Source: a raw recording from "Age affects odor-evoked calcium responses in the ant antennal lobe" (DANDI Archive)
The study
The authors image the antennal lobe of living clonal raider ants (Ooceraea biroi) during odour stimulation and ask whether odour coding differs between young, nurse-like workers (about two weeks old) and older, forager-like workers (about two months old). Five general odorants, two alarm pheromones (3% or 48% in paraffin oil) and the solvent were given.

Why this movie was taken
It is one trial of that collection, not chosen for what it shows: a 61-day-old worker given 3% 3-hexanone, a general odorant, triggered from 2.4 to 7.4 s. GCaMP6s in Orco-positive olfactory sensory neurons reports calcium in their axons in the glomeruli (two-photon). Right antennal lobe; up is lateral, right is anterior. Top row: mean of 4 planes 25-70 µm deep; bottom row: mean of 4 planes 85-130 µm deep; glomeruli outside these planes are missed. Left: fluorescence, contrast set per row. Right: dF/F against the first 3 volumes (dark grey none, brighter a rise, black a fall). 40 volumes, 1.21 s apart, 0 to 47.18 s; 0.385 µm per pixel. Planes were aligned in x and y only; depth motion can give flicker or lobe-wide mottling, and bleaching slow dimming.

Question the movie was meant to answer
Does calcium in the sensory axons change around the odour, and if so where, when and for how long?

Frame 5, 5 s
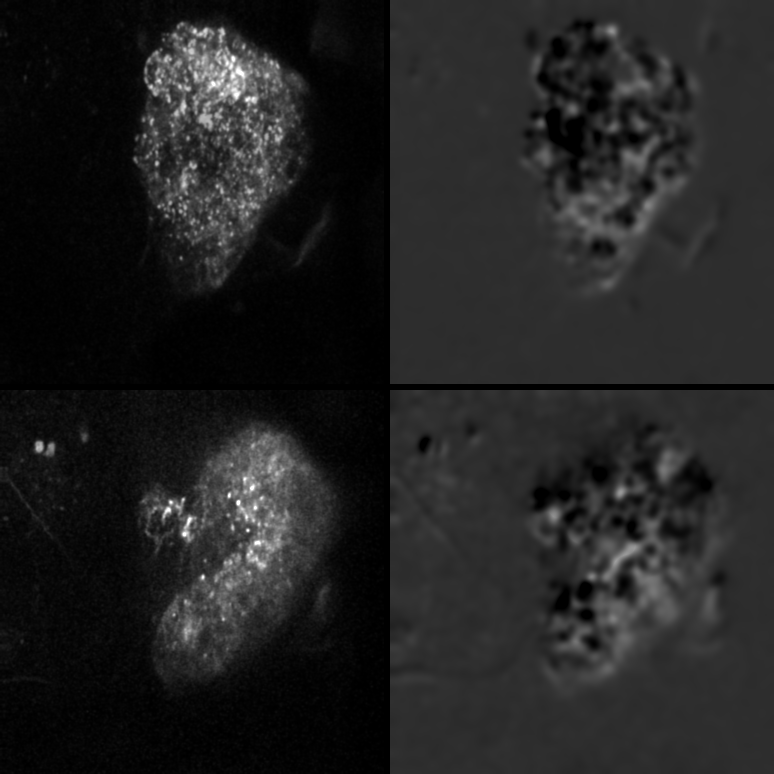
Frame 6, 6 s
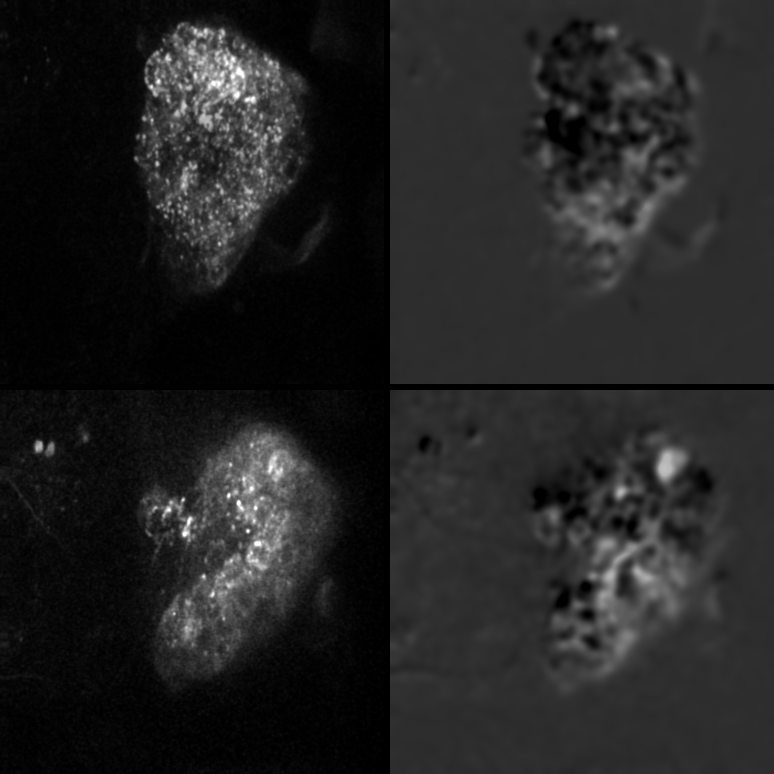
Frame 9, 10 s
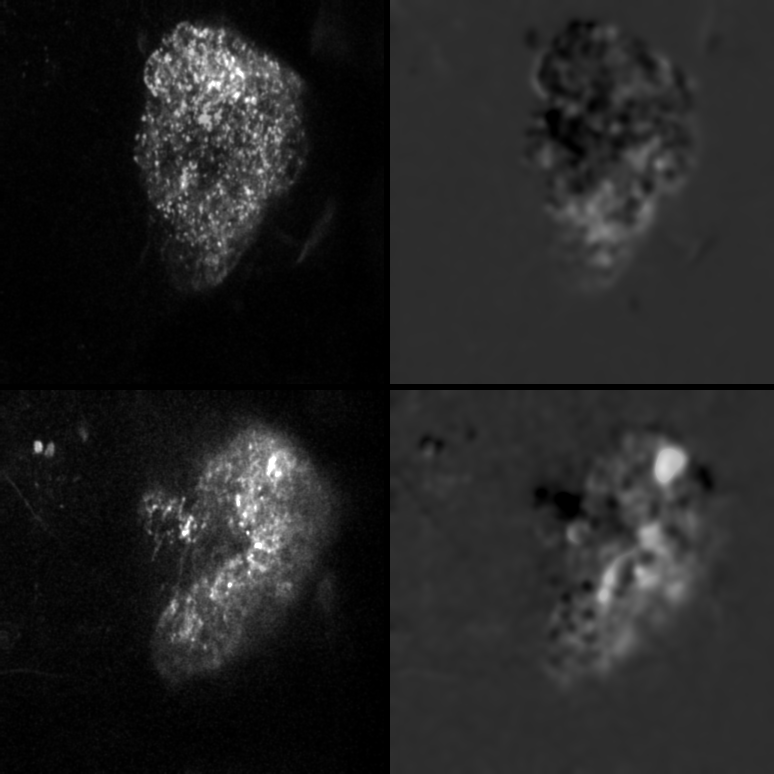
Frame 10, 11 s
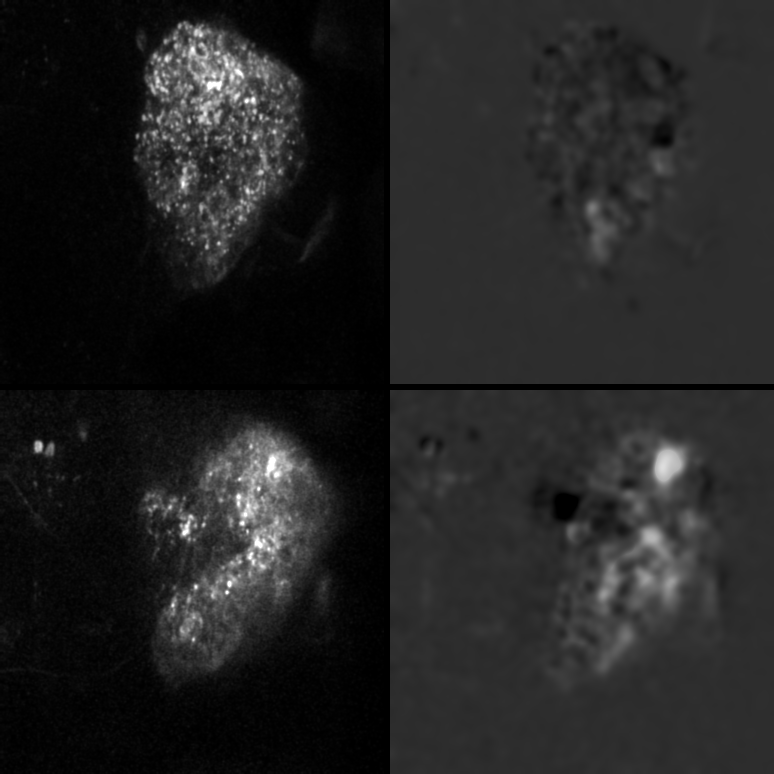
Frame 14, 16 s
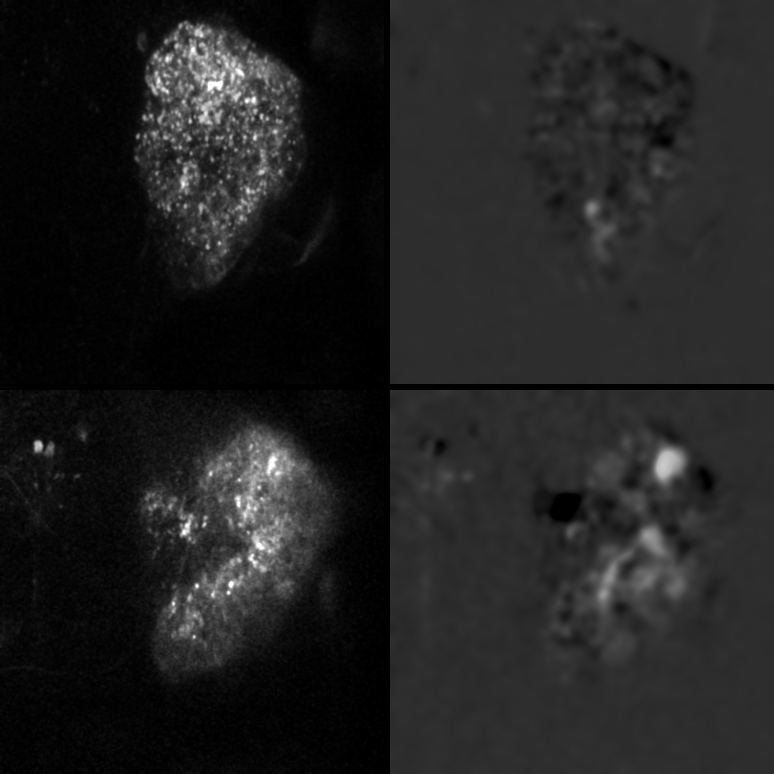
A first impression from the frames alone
One sensory glomerulus peaks after the odour valve closes and stays raised for the rest of the trial. Seen: GCaMP6s in a compact patch appears at 5 s, is convincing at 6 s, keeps growing after closure at 7.4 s, peaks at about 10-12 s, is still about half-peak at 36 s and has not reached baseline at 47 s. It keeps its place while the surrounding mottling changes. Known: GCaMP6s itself decays within seconds at most, so calcium must be maintained or cleared unusually slowly. Inference: lingering odour, slow receptor-Orco shut-off, a sustained after-discharge or slow terminal calcium clearance. A lasting signal of this kind could let the ant hold a trace of an odour after it is gone, but it could equally be a delivery artefact.

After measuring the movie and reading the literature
Ant smell-nerve signal outlasts the odour by tens of seconds
After a five-second puff of a general odorant, calcium in one cluster of an ant's smell-nerve endings rose quickly and took about 26 seconds to fall by half, and about 16 seconds in a second trial of the same ant, for a reason these films cannot settle.

The decisive tests for cause, an odour measurement at the antenna, spike recording and full depth correction, cannot be run on these films. What follows separates what is seen from what is guessed.

Seen: a compact patch at the lateral-anterior edge of the deep planes brightens from 4.8 s, reaches dF/F 1.3 at about 10-11 s and falls with a half-time near 26 s. It beats 150 of 150 comparison discs. It responds in 2 of 2 3-hexanone trials of this ant and not at matched coordinates under 4-methyl-3-heptanol. Its trace does not follow movement of the surrounding pattern (r 0.04) and the whole patch brightens. Averaging four planes 15 µm apart could blur neighbours and distort the tail, where the tissue pattern never fully returns to baseline, so the level at 47 s is above chance but imprecise.

Two corrections. The peak after closure fits delivery lag: onset comes about 2.4 s after the trigger and the climb lasts about 5 s, the pulse length. And the slow fall is not unique to this patch. Ten patches chosen by eye all have decay constants of 13-31 s. An automatic list of 32 sites is wider: of 22 that are even and fairly steady, 1 is under 8 s, 14 are 8-35 s and 7 longer. The four fastest sites of the 32 track movement, as do both slow patches in one other ant. Of five other movies, the slow fall is robust to movement in two.

Inferred: the cause is open. One medial patch in the repeat trial is flat through the odour, jumps about 8 s after closure and fades with a constant of 22 s. That hints that slow fading needs no matching odour pulse and favours slow calcium handling in the terminals. It is one event in one of two trials, with unknown trigger, and continued firing would look the same. Against a fixed clearance rate, the main patch fades at 31 s in one trial and 18 s in the other. I give slow clearance about 40%, lingering odour 35%, sustained receptor activity or firing 18%, artefact 7%.

The source paper passages do not discuss persistence but sum responses through frame 40 and average the peak after closure. The nearest known result, which I opened, is fly sensory terminals holding calcium for 40-90 s after a 5 s odour, partly from internal stores (PMC3226658); another fly study found most responses fell quickly (PMC5960692). This is a new example of a known kind. Nothing here tests whether the ant uses the trace as memory.

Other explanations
1. Lingering odour (about 35%). For: two patches in the main trial fall roughly together; 4-methyl-3-heptanol starts only at about 8.5 s although 3-hexanone starts at 3.6-4.8 s; no concentration measurement in the Methods passages read. Against: the one late patch is not locked to the pulse; 600 mL/min air continues.

2. Sustained receptor or spike activity (about 18%). For: seen in flies (PMC4735300, PMC4994068). It would also fit the late patch. Against: nothing direct; no spikes recorded.

3. Depth motion, averaging or display artefact (about 7% for the main decay). For: pattern correlation never fully recovers; steps at 25 and 38 s; both slow patches in rec_16037794 track pattern mismatch (r about -0.7). Against: the main trace does not (r 0.04), nor its repeat (r -0.13); the whole patch brightens; bleaching has the wrong sign.

4. An odour memory used by the ant: not tested.

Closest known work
NEAREST: PMC3226658 (opened, passages). Drosophila ORN axon terminals, 5 s odour, GFP-aequorin: first-application durations about 67, 40 and 90 s, shortened by blocking internal stores. Same: compartment, pulse length, time scale. Differs: fly, different probe. Left as new: only the ant example in an unidentified patch, and one late event.

PMC5960692 (opened): fly ORN axons; a prolonged class (about 27%), but most positive responses fell rapidly and reached baseline within 20 s, and ORN patterns held no odour memory. PID-checked odour. Speaks against a general slow terminal.

PMC4735300 (opened, passages): Or42b fires for minutes after a 0.5 s pulse of particular ligands; spikes, ligand-specific.

PMC4994068 (opened, passages): sustained post-pulse firing at high concentration; lingering odour vs intracellular cascade left open.

PMC2841603 (opened, passages): Camponotus projection neurons return over several seconds after 1 s odour, some with prolonged tonic components; second-order neurons, shorter.

PMC6581506 (opened, passages): slow ORN-terminal calcium dynamics in fly.

PMC13733831 (opened, abstract only): spontaneous OSN calcium events in clonal raider ant pupae; relevant only to the late patch.

The 2023 Hart et al. companion paper was not found; one guessed id was not in the collection.

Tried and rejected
Saturation, repeated frames and bleaching: rejected. ROI size: half-time of the main patch is stable. Fits with a free offset hit their bounds and were not used.

Withdrawn: that slow decay (13-31 s) holds for every patch. The automatic list of 32 sites includes four with tau under 8 s (main y102 x230 and y157 x218; rec_16034164 top y170 x251 and y136 x292). All four track pattern mismatch (r -0.60 to -0.75), so depth motion is likely, but one passes the loose steadiness filter. No clean fast-decaying patch was found to serve as a within-trial control, so whether the method would show one at this sampling is not demonstrated.

Also against: a second patch in rec_16034164 falls further than the main one (0.22 vs 0.34 at 29-36 s); both slow patches in rec_16037794 track pattern mismatch. The late patch's site shows no such event in the main movie.

Projection: each row averages four planes 15 µm apart, so neighbouring glomeruli may be merged and a small depth shift could change amplitude. 25 of 33 planes were not available. That could distort the tail; it is unlikely to create the response.

